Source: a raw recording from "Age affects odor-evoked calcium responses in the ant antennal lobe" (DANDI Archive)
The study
The authors image calcium in the antennal lobe of living clonal raider ants (Ooceraea biroi) to ask whether odour coding differs between young, nurse-like ants (about two weeks old) and older, forager-like ants (about two months old). Ants received five general odorants and two alarm pheromones, at 3% or 48% in paraffin oil, or the solvent.

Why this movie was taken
It is one recording of that collection, not chosen for what it shows: a 61-day-old worker given 3% 4-methyl-3-heptanone, an alarm pheromone, triggered from 2.4 to 7.4 s. GCaMP6s in Orco-positive olfactory sensory neurons reports calcium in their axons in the glomeruli. Right antennal lobe, two-photon; up is lateral, right is anterior, though the picture may be rotated or mirrored. Top row: mean of four planes 25-70 µm deep; bottom row: mean of four planes 85-130 µm deep. Left: fluorescence. Right: dF/F against the first three volumes (dark grey no change, brighter a rise, black a fall). 40 volumes, 1.21 s apart, 0-47.18 s; 0.385 µm per pixel. Only 8 of 33 planes are used, so some glomeruli are missed. Planes are aligned in x and y only; depth shifts can cause flicker or mottling, and bleaching slow dimming.

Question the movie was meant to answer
Does calcium change in the antennal lobe around the odour stimulus, and if so where, when and for how long?

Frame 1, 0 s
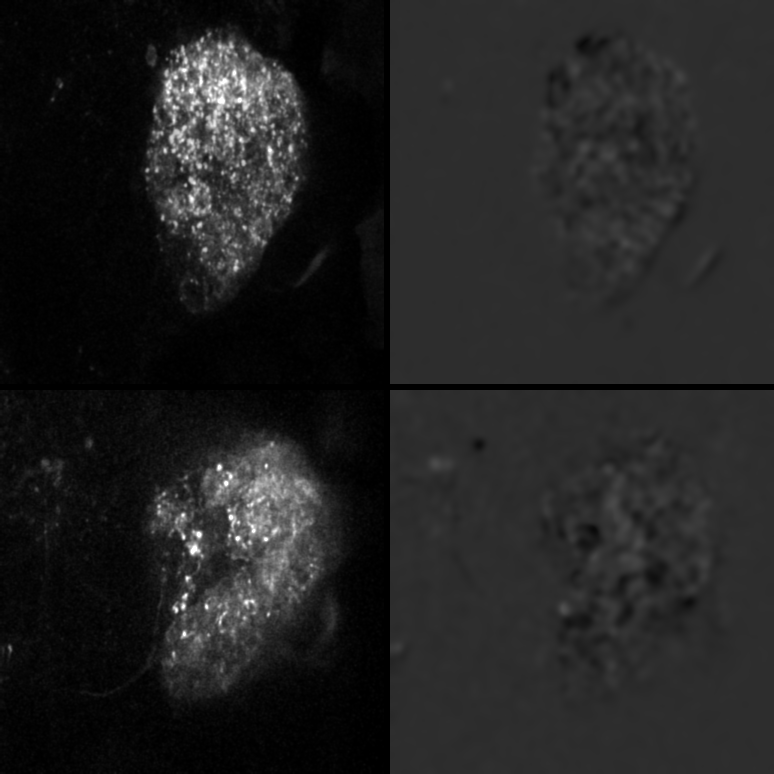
The olfactory sensory neurons are at rest, about two seconds before the pheromone is triggered. Their cell bodies sit in the antenna and send axons into this antennal lobe, where axons of neurons sharing a receptor generally converge on one glomerulus and synapse onto projection and local neurons. Orco is the co-receptor that odorant receptors need to form working channels. When an odorant opens them, the neuron fires, calcium enters its terminals and transmitter is released; GCaMP6s reports that calcium, so it shows the lobe's input rather than its output.

In the superficial planes labelled terminals fill the neuropil almost completely, with bright puncta that are probably axonal swellings or indicator accumulations. Deeper, axons surround a dimmer core, probably occupied by unlabelled neurites of other lobe neurons. This brightness reflects indicator amount as well as resting calcium, so it does not by itself mean activity.

The dF/F shows only fine mottling in both depth ranges, with no glomerulus-sized rise; the dark patches beside bright puncta fit slight movement better than inhibition. This volume is also part of its own baseline. Ants have hundreds of glomeruli, and earlier work in this species found that alarm pheromones activate only a few, so the test is whether 4-methyl-3-heptanone evokes a confined, stimulus-locked rise in this older worker.

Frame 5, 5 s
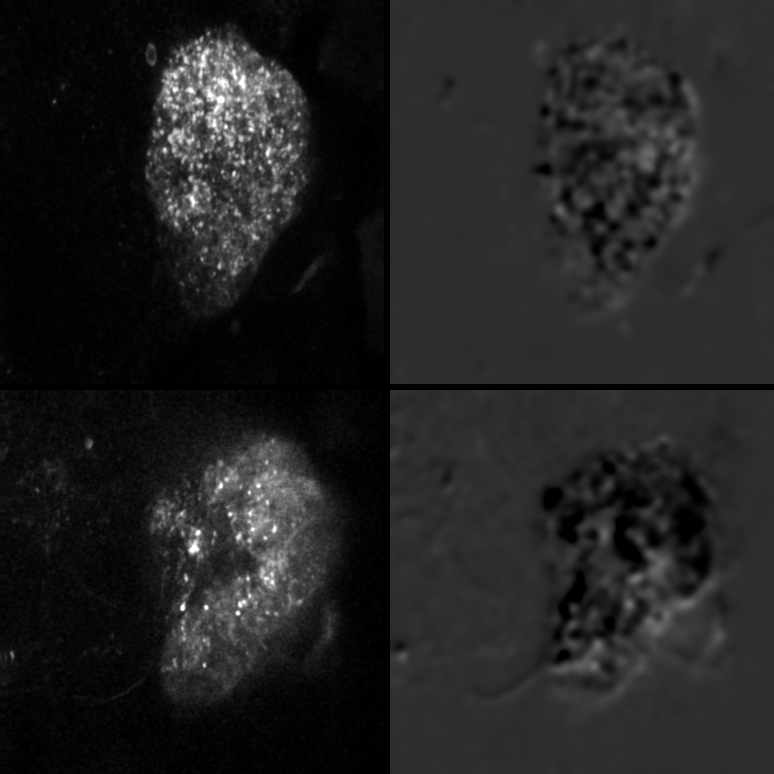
The pheromone has now been on for about 2.4 s, but the sensory axons show no glomerular calcium rise that can be told apart from movement. Rises of about 20-40% at the top and posterior edge of the deep lobe are already present at 2.4 s, the volume in which the trigger opens, and remain at 3.6 s. They are probably too early for odour input: in another ant given 48% 3-hexanone, terminals brighten strongly only by 4.8 s. A small bright streak in the superficial lobe at 3.6 s lies against equally sharp dark bands and is gone one volume later.

By 4.8 s the tissue has probably shifted in depth. The ring-like profile at the superficial lobe's narrow end disappears, and bright and dark edges outline the deep lobe and even a fibre outside it. The deep puncta now resemble those at 1.2 s, before the odour, more than those at 3.6 s. The widespread apparent falls therefore need not mean that sensory neurons were inhibited.

The ant may have moved in response to the alarm signal, but the lobe had already visited a similar position before the odour. In other recordings from this ant, an equally abrupt shift accompanies isopropanol at this time and none accompanies a repeat of the pheromone, so spontaneous muscle or haemolymph movement is more plausible. A weak, local response could still be hidden beneath it.

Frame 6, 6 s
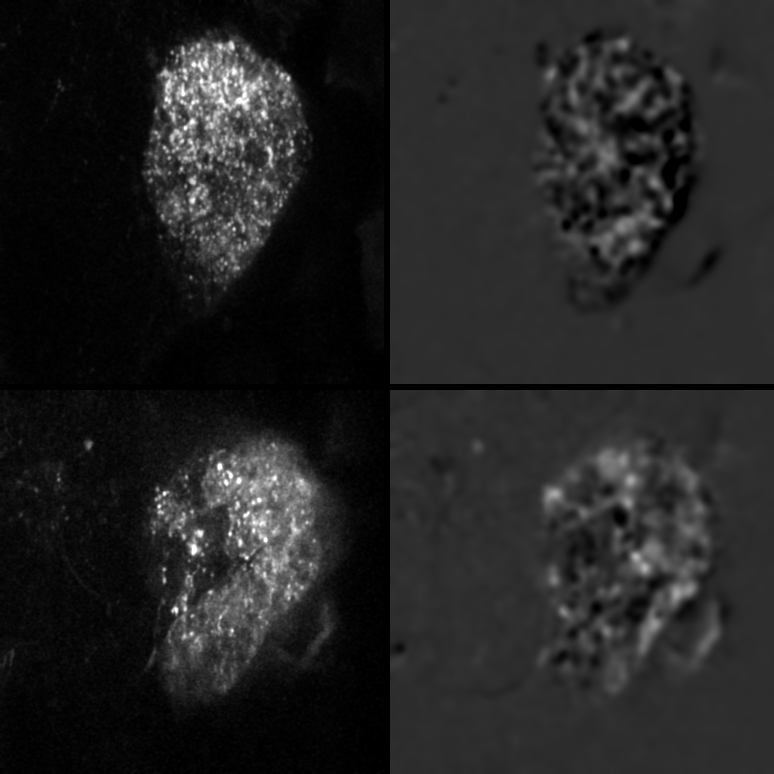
The lobe has shifted again about 3.6 s into the pheromone, and no sensory-axon response can yet be separated from that displacement. In the deep planes, the widespread apparent falls have given way within one volume to mainly rises. At the same time, the unlabelled core is more sharply outlined, a cleft appears beside it, and the thin fibre seen curving away from the lobe is replaced by one at another angle. Different tissue is therefore probably in focus, which weakens inhibition further as an explanation for the earlier falls.

The bright band along the deep lobe's margin is matched by brightening of a strand outside it, so it looks like a displaced edge rather than firing axons. The rounder rises near the top of the deep lobe and beside the core are roughly glomerulus-sized. The top one, however, strengthens a site that had already brightened at 2.4 s, probably before odour input could arrive, and the one beside the core lies among newly focused puncta. Real input there would have to persist when the lobe changes position.

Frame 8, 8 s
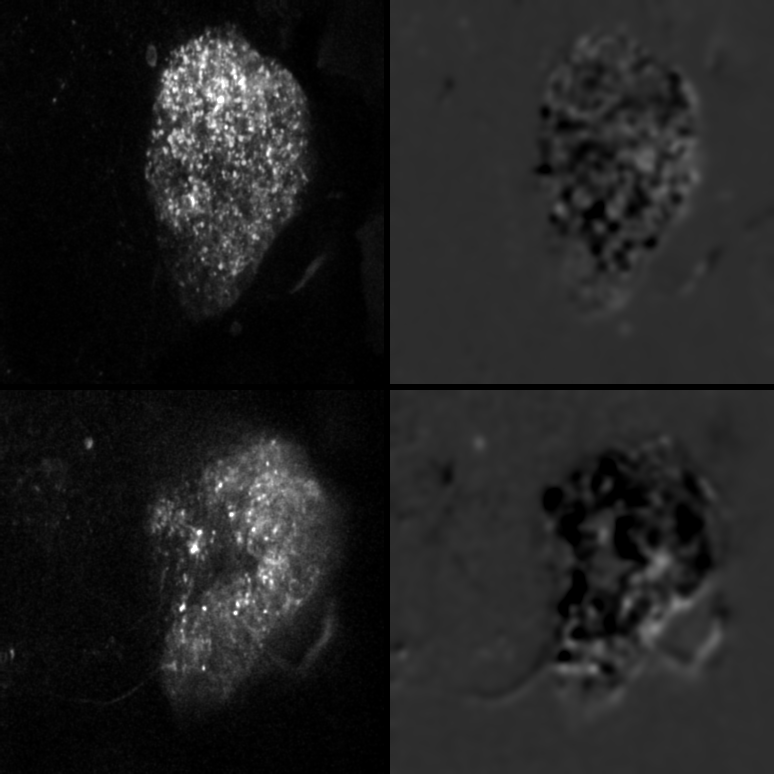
The pheromone pulse ended about a second ago, and most of the candidate input from the sensory axons has failed the persistence test. At 7.3 s, still during the odour, the deep lobe's bright margin and the strand outside it faded together, as expected of a displaced edge. The rounder rises near the top of the deep lobe and beside the core remained. By 8.5 s the top one had become an apparent fall below baseline, which decay of the indicator alone cannot produce.

The lobe has moved again in that one volume: the cleft is less distinct, the long curved fibre is back in focus and the margin and strand brighten together once more. The falls across the deep lobe therefore resemble those at 4.8 s and are poor evidence for inhibition at odour offset.

The patch beside the core drops from about 43% to 13% in that volume. What is left is a smoother spot about 7 µm away, over a compact clump of terminals that was also in focus at 1.2 s, before the odour, and at 4.8 s. It is the best remaining candidate, because the clump is brighter than it was at 1.2 s, but those positions do not match exactly and it may still be displaced tissue.

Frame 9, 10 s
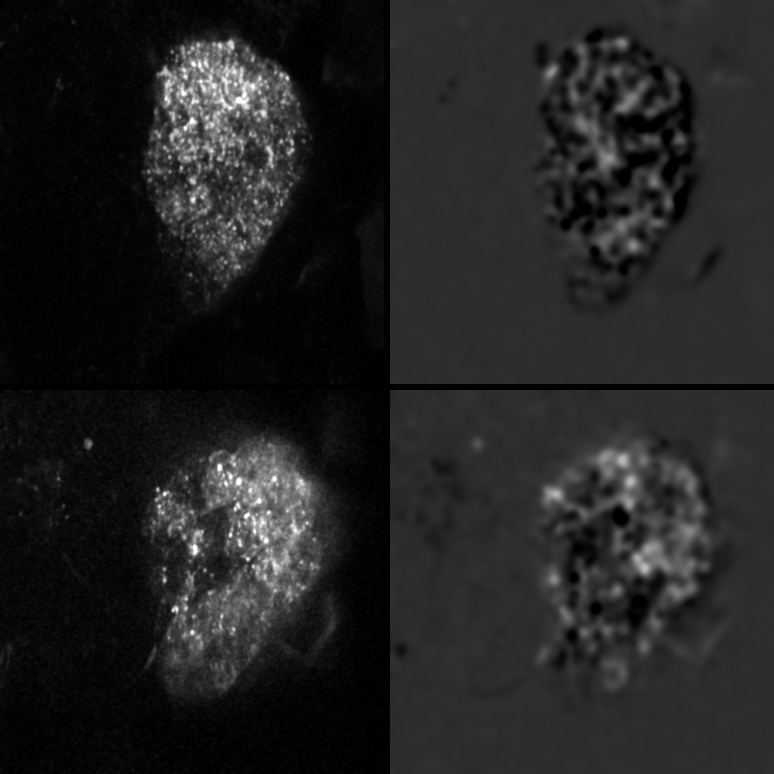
The lobe has swung back towards the arrangement seen at about 6 s, so the widespread rises 2.3 s after the pheromone ended are poor evidence for a delayed or offset response. Across the upper and anterior deep lobe, apparent falls have become rises within one volume. The same volume restores the cleft and a sharply outlined core, and the long curved fibre gives way to a short one at another angle. The tissue appears to rock between two depths, probably from muscle or haemolymph movement. Superficially, the lobe's margin and the strand outside it darken together, again fitting displacement.

The patch beside the core returns to about 45%, almost exactly its strength at 7.3 s, after dropping to 13% between. Residual calcium should not fall and recover like this unless the axons fired again, so the return with the old position favours displaced terminals. It now merges with the broader anterior rise. A faint ring at the deep lobe's narrow end, visible at 6 and 7.3 s but lost at 8.5 s, also comes back, so it is probably a glomerular outline passing in and out of focus.

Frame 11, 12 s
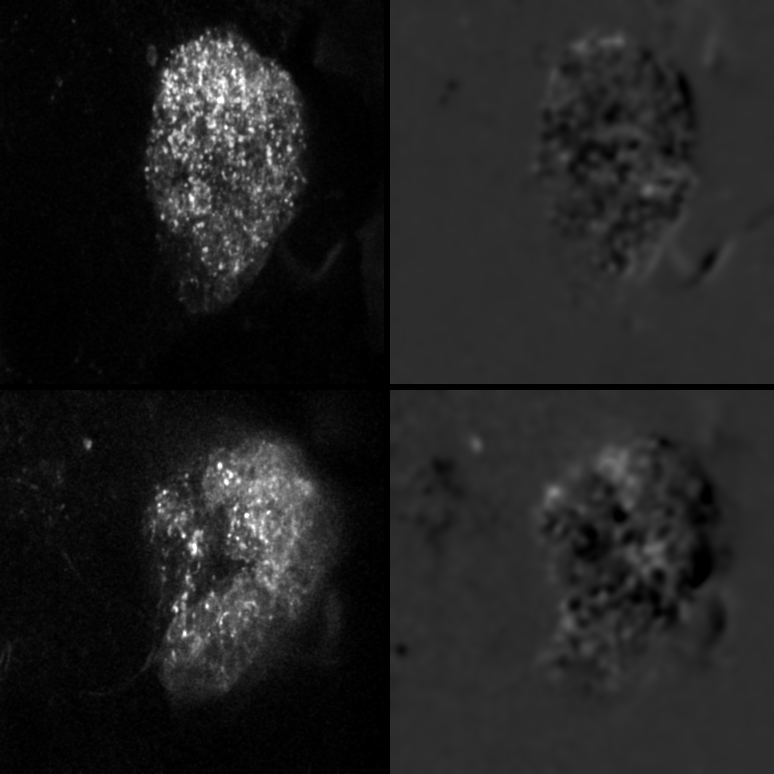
The superficial lobe has settled close to its resting position 4.7 s after the pheromone ended, and with the displacement mostly gone its sensory axons show no strong, glomerulus-sized calcium rise. The coarse mottling persists at 10.9 s, then subsides within one volume as the narrow-end profile returns. This supports movement as its cause, although a brief response could already have decayed.

In the deep lobe, the broad anterior rises fade by 10.9 s, and by 12.1 s the anterior margin and the strand outside it darken together, again fitting displacement. The faint ring at the narrow end has failed to persist, so it was probably an outline passing through focus.

The patch beside the core remains, but at about 20% instead of 45%. Nearly all of that loss came in one volume, by 10.9 s, together with the surrounding rises, so movement explains it better than fading calcium in sensory terminals. A smoother rise near the top of the deep lobe has lasted three volumes, but that site was already raised at 2.4 s and showed a fall at 8.5 s, so it is not a clean odour response.

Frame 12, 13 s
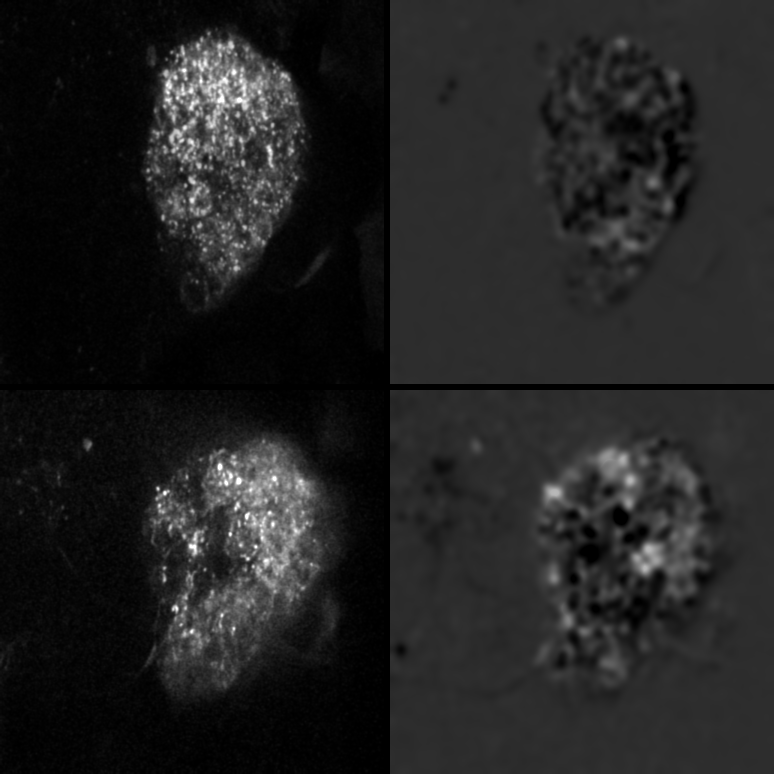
The deep lobe has moved again 5.9 s after the pheromone ended, and the rises in its sensory axons have come back with that shift, so renewed odour input is unlikely. Within one volume the long curved fibre is replaced by a short one at another angle, much as at 6 and 10 s, and the anterior neuropil turns from mostly falls to a broad rise.

The patch beside the core brightens again too, as a cluster of spots near sharp, round falls where baseline puncta have probably left focus. Indicator decay should not reverse like this without new calcium entry, so its fading at 12 s now looks more like displacement than GCaMP6s decay. Sustained calcium could still be hidden underneath, since the patch recurs at one site.

Superficially, the strand outside the lobe is back near baseline and the narrow-end ring is clear. A broad, mottled rise of roughly 20% towards the narrow end is back as well. It was also present at 6, 7, 10 and 11 s but absent at 8.5 and 12.1 s, so it switches too abruptly to be a simple fading response. The two depths are probably not moving together.

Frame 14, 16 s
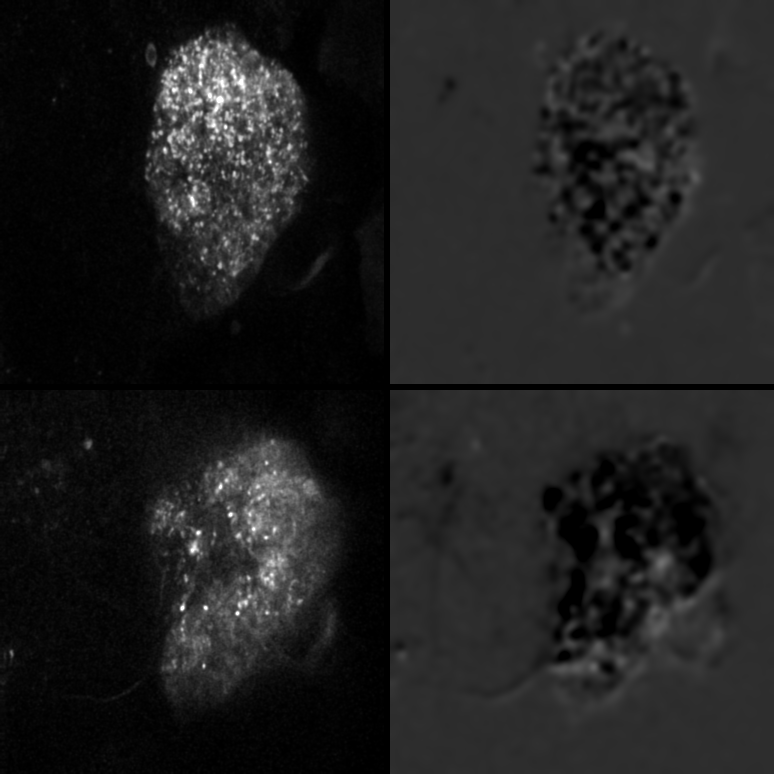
The deep lobe first holds still and then swings back, and what its sensory axons show again follows position rather than the pheromone, which ended 8.3 s ago. Between 13.3 and 14.5 s, with the same puncta and fibres in focus, the rises fall by only about a tenth. Calcium left from a pulse could decline that slowly, since strong responses to 3-hexanone in another ant faded over tens of seconds, so this pause alone does not separate residual calcium from a fixed displacement.

The next volume does better. By 15.7 s falls cover much of the deep lobe, the long curved fibre returns and the margin and outside strand brighten together, and the puncta closely match those at 4.8 s. Inhibition remains unlikely.

The patch beside the core drops to a dimmer, smoother spot over the clump of terminals that was in focus at 1.2, 4.8 and 8.5 s. The clump is about 30% brighter than at 1.2 s, before the odour. The match in position is imperfect, but real input there is not excluded. The superficial narrow-end ring also disappears in this volume, amid new falls, so here the two depths do move together, unlike at 13 s.

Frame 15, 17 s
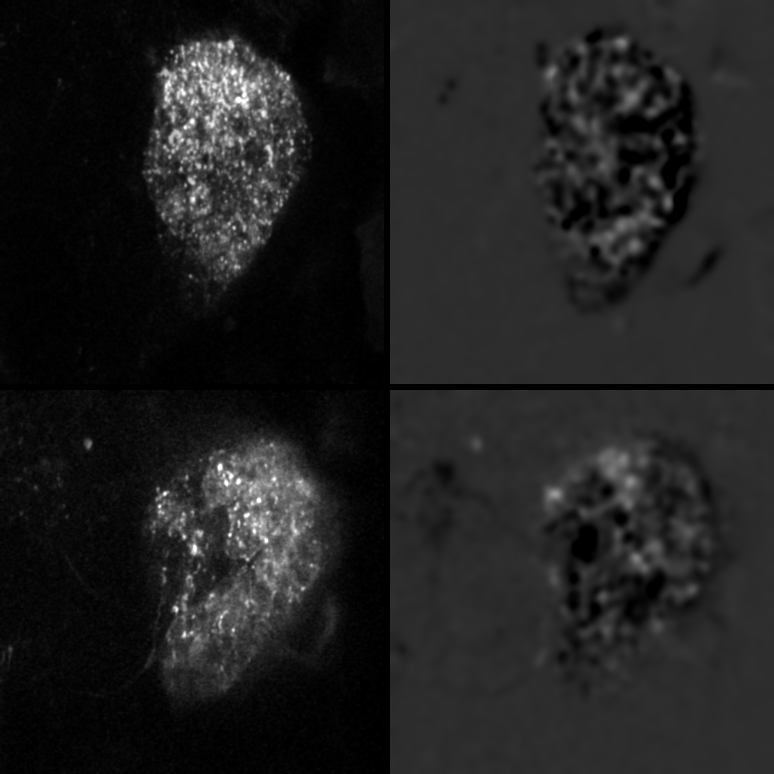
The lobe has shifted once more 9.5 s after the pheromone ended, so the new rises in its deep sensory axons are probably displaced terminals rather than late odour input. Most of the anterior deep lobe goes from a fall to a weak rise within one volume, while the core sharpens, the cleft reopens and the long curved fibre gives way to fibres at other angles. The strongest rises, at the top and posterior edge, lie on clusters of puncta newly in focus, and the posterior one replaces a deep fall.

The patch beside the core loses ground as a candidate. Its smooth spot breaks into smaller ones nearer the core, beside a sharp new fall, whereas a responding glomerulus should keep its shape as calcium declines.

The superficial lobe moves too: its anterior margin and the outside strand darken together. Its scattered rises, some toward the narrow end, are therefore not clear glomerular activity.

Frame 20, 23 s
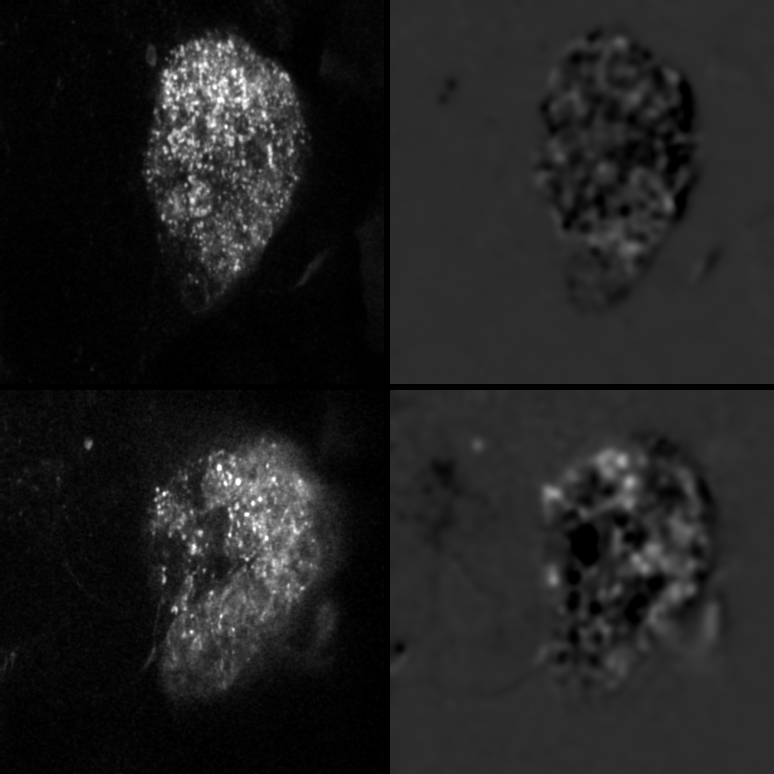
The lobe keeps rocking up to 15.6 s after the pheromone ended, and its sensory axons show no new rise that outlasts the movement. The superficial axons supply a useful control: at 18.2 s the narrow-end profile and outside strand return and both rises and falls almost vanish, including the rise toward the narrow end. That rise is back by 19.4 s and persists to 23 s, but sustained calcium should not have dropped out for one volume, so it is probably displaced terminals. A brighter central streak stands out at 21.8 s, amid the deepest falls, and is gone by the next volume.

In the deep lobe, rises at the top and posterior edge recur over the same bright puncta but swing widely, from about 15% to 60% at the posterior edge, so this part has not settled. The deep fall lies over bright puncta at the core's posterior border rather than in the unlabelled core. These puncta have dimmed by about a third and do not recover with each swing, which suggests slow drift or bleaching more than rocking. Rises beside the core also remain, near 30%, without a steady decline; ongoing firing is not excluded.

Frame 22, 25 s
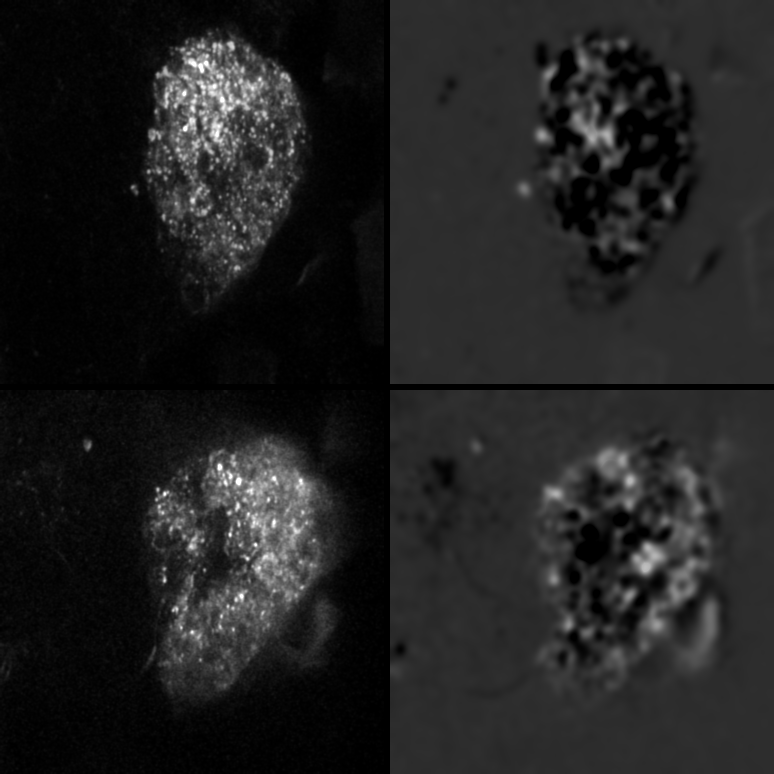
The deep lobe swings briefly toward its resting depth and away again, so its sensory axons still show no rise that can be tied to the pheromone, which ended 18 s ago. At 24.2 s the long curved fibre returns and the rises at the top and posterior edge shrink to 10-15%; by 25.4 s they are back over the same puncta. Calcium in terminals should not switch off and on together like this.

The patch beside the core does not drop with them. It strengthens in both volumes, from about 30% to 60%, and by 25.4 s a small ring of labelled axons, probably a glomerular outline, is clear at its site. That points to a glomerulus moving into focus, or to ongoing firing, rather than to fading odour input. The fall over the puncta at the core's posterior border and the outside strand's brightening persist too, so the return at 24.2 s was incomplete.

Superficially, the axons show deep falls around a central rise, as at 21.8 s, and by 25.4 s a spot beyond the posterior margin has come into focus, which again suggests movement rather than inhibition.

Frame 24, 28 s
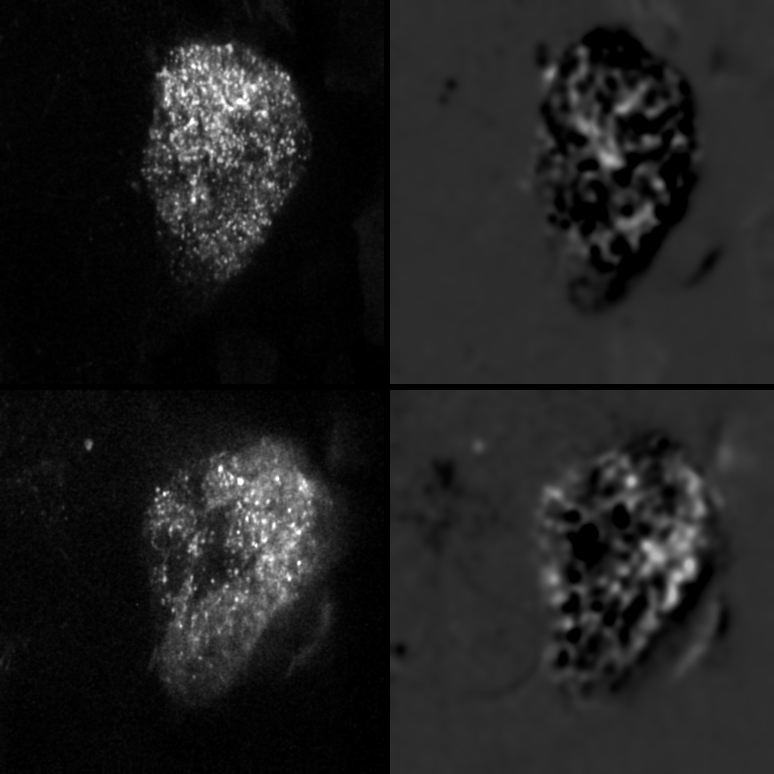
The lobe slides into a new position by 27.8 s, about 20 s after the pheromone ended, and its sensory axons show changes at the tissue edges rather than input to a glomerulus. In the deep planes the anterior margin brightens while a sharp dark band opens just outside it, and the outside strand thins and shifts. This pairing is what a retreating edge produces, whereas firing terminals would brighten without darkening the space beside them.

The patch beside the core dips slightly at 26.6 s and recovers at 27.8 s to about 60%, where it abuts the broader anterior rise. It still lies on the ring-like outline that came into focus at 25 s, so it may show a glomerulus displaced rather than responding. The rise at the top of the deep lobe fades over both volumes, but it has come and gone with position before.

Superficially, the narrow-end ring is lost first, then falls cover the lateral edge as the lobe's outline draws inward, so inhibition remains unlikely. The central rise lasts all three volumes, but it changes shape among newly focused puncta. Slow, ongoing firing there is not excluded; a link to the odour is unsupported.

